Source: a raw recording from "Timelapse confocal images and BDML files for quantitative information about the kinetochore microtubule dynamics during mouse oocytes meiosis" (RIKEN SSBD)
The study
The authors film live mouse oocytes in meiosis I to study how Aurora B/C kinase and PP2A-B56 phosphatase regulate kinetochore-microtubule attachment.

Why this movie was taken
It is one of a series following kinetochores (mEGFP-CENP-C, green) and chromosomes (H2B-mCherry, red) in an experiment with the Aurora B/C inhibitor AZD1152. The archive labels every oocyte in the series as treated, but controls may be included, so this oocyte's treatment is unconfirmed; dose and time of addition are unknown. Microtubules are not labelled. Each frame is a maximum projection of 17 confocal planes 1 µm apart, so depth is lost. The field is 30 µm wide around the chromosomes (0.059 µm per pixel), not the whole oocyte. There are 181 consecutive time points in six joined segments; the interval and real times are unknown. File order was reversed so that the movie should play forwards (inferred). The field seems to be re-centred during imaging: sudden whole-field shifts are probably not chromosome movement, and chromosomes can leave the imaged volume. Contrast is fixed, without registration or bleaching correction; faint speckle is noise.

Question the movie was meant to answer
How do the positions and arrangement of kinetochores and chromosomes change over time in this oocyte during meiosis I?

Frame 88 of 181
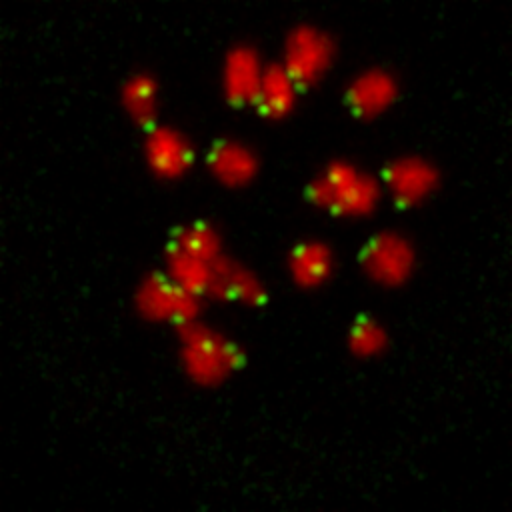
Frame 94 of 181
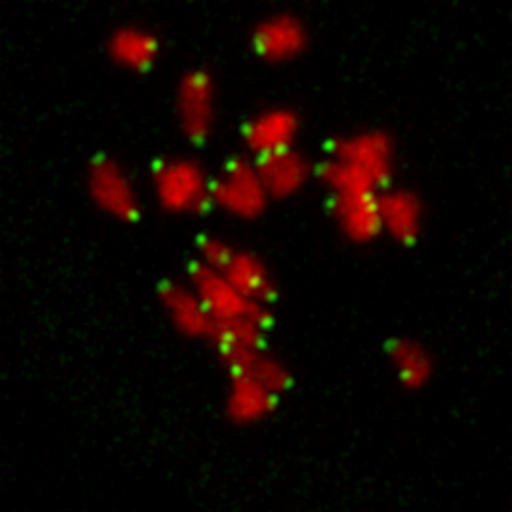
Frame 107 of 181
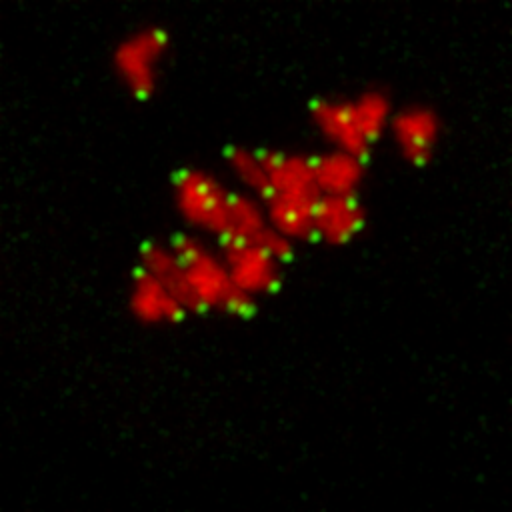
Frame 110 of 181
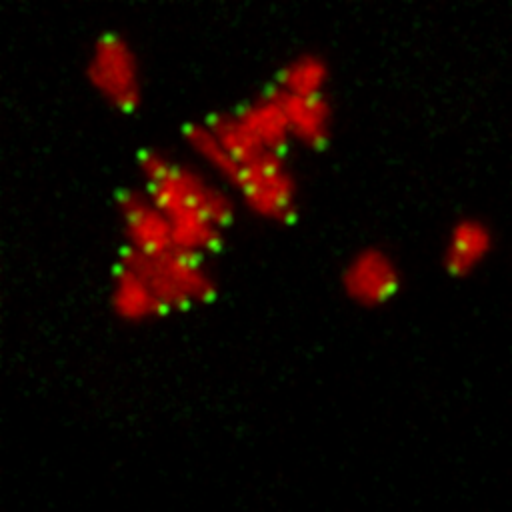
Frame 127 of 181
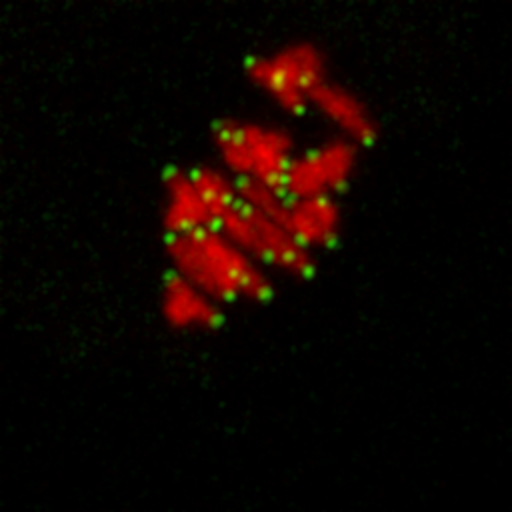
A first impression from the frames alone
Two bivalents travel poleward as companions, then turn their kinetochores round at the far end. Seen: both outliers lie well beyond the band with paired CENP-C foci facing mostly away from it (109-110). Both stay several micrometres apart and far out at 114-119, and by 119 both face the band. One is then stretched at the band's end by 124. Inference: both probably reached the same pole region and passed or circled it, so their kinetochores kept pointing at the pole while the bodies overshot. The shared path suggests a common pole or microtubule-organising centre. An alternative is new capture by microtubules from the opposite pole while they stayed in place.

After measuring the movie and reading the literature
Two stray chromosome pairs turn and return
In one mouse egg cell, two chromosome pairs strayed about 16 micrometres from the main band and came back with their attachment points leading; for one of the two, those points kept aiming at one nearly fixed spot as it went past, but a shared spot for both is not shown.

In meiosis I a bivalent reaches the plate when its homologous kinetochores engage opposite poles. In this oocyte, two bivalents first stray far from a largely formed plate.

Tests that are missing or failed come first. There is no pole marker, microtubule label or depth. A pole shared by the two bivalents is not supported: each one's fitted point fails to predict the other (errors up to 91° and 58°), and a joint fit does not beat random rotations (p=0.07-0.09). B's turn cannot be predicted from its earlier frames (46-121° error).

What is seen, in 2 of 2 bivalents of 1 oocyte: A reaches 15.9 µm from the plate at frame 112, B 17.1 µm at frame 117, 5-8 µm apart, and both return. A is stretched into the band end at 120-121 and B joins at 125-126. The first reader's details need correcting: at 109-110 only B faces away; A is sideways, and faces the band at 112, five to six frames before B.

Does the turn follow a pole? For 1 of 2, probably. A's kinetochore side aims at one point through 108-116 (4.8° error; uniform rotation 15.9°), and a point fitted on 108-111 predicts 112-117 to 6-18°. This depends partly on smoothing the plate angle: unsmoothed, the error is 11.6° and leave-one-out 24°. B fits a point in-sample (7.1° against 15.4°), but new capture from the other side is a serious rival for it. The windows were chosen after seeing the data. Over 108-120, uniform rotation does about as well or better for both.

From 118-119 overshoot no longer explains the pictures: kinetochores lead back toward the band and B points 107-150° away from the earlier spot. Engagement toward the plate or opposite pole fits; the attachment is inferred.

Could processing produce it? The excursion and return, no: compact bodies with foci, no jump or repeated frame. The angles, partly: maximum projection hides tilt, and band-shape changes move the plate angle.

Generality: 0 of 3 other oocytes show bivalents so far from a formed plate before anaphase, so the pivot was untestable there; two earlier tracks in this movie do not clearly repeat it. Treatment is unknown, so no drug effect is claimed.

In print, the nearest opened work is PMC2615114, near-pole orientation then far-pole engagement in fly oocytes; reorientation of polar chromosomes is known in somatic cells (PMC9101661, PMC12540835), and repeated reorientation in mouse oocyte meiosis I is stated in PMC5957430. The source paper was not found. What is left is one clear and one possible example of a known kind of behaviour. Cep192 with CENP-C in 3D would decide.

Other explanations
1. New opposite-pole capture alone, with bodies staying in place. Against for A: it turns 92° while moving 9 µm outward (108-112). For B it is a serious rival: B faces out until 113, flips at 114-118 while moving only about 3 µm, and the out-of-sample pivot test fails. About 10% for A, 35% for B; as step 2, likely for both.
2. Uniform or random turning of unattached bivalents. Against: worse in-sample fits (15-16° against 5-7° for 108-116). For: over 108-120 a uniform rotation does as well or better (A 15.9 against 14.4°, B 26.7 against 33.9°). About 15%.
3. Kinetochores aim at each other or a tether. Errors 12-75° (A), 23-73° (B). About 3%.
4. Projection or plate-angle error. The raw plate angle ranges 29-56° and changes A's fit; tilt out of plane could mimic part of a turn. About 10% as sole cause.
5. A free MTOC cluster in place of the spindle pole: not distinguishable from step 1.

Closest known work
Nearest opened: PMC2615114 (passages), Drosophila oocyte prometaphase I. Centromeres of achiasmate homologues on one half-spindle point to the nearest pole (9/9 fixed images); proposed to lose it, engage the far pole and cross. Same: mono-orientation, then re-engagement. Differs: achiasmate fly chromosomes, no frame-by-frame pivot. Left as new: one tracked example in a mouse oocyte.
Others opened as passages:
- PMC9101661: review of polar chromosomes behind the pole; mainly somatic.
- PMC12540835: polar kinetochore pairs reorient toward the spindle axis and stretch while congressing; human cells; like step 2.
- PMC5957430: fly spermatocytes; contrasts them with multiple cycles of reorientation in mouse oocyte meiosis I.
- PMC12457643: mouse oocyte, Cep192-marked poles; its reference list has Rieder 1986 on mono-oriented chromosomes.
Tried, not available: PMC2113830.

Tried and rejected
- One shared stationary pole: 27° error over 108-119 (p=0.067); 17° over 108-114 (p=0.088); cross-prediction fails.
- Pole from the A-B crossings in 108-111 tested on 112-119: A 29°, B 71°, against 40° and 101° for the plate centre, 53° and 103° for the opposite pole. B lies about 1-2.5 µm from that spot at 112-114, where small position errors give large angles.
- B out-of-sample: failed.
- Mutual pointing: rejected.
- Duplicate or jump frames: none.
- The distance scan recovers A and B, so its negative elsewhere counts, within a 30 µm projected field. The automatic tracker of a check recovers A and B as tracks, but extends them past the turn (A 14.5°, p=0.06; B 52°).

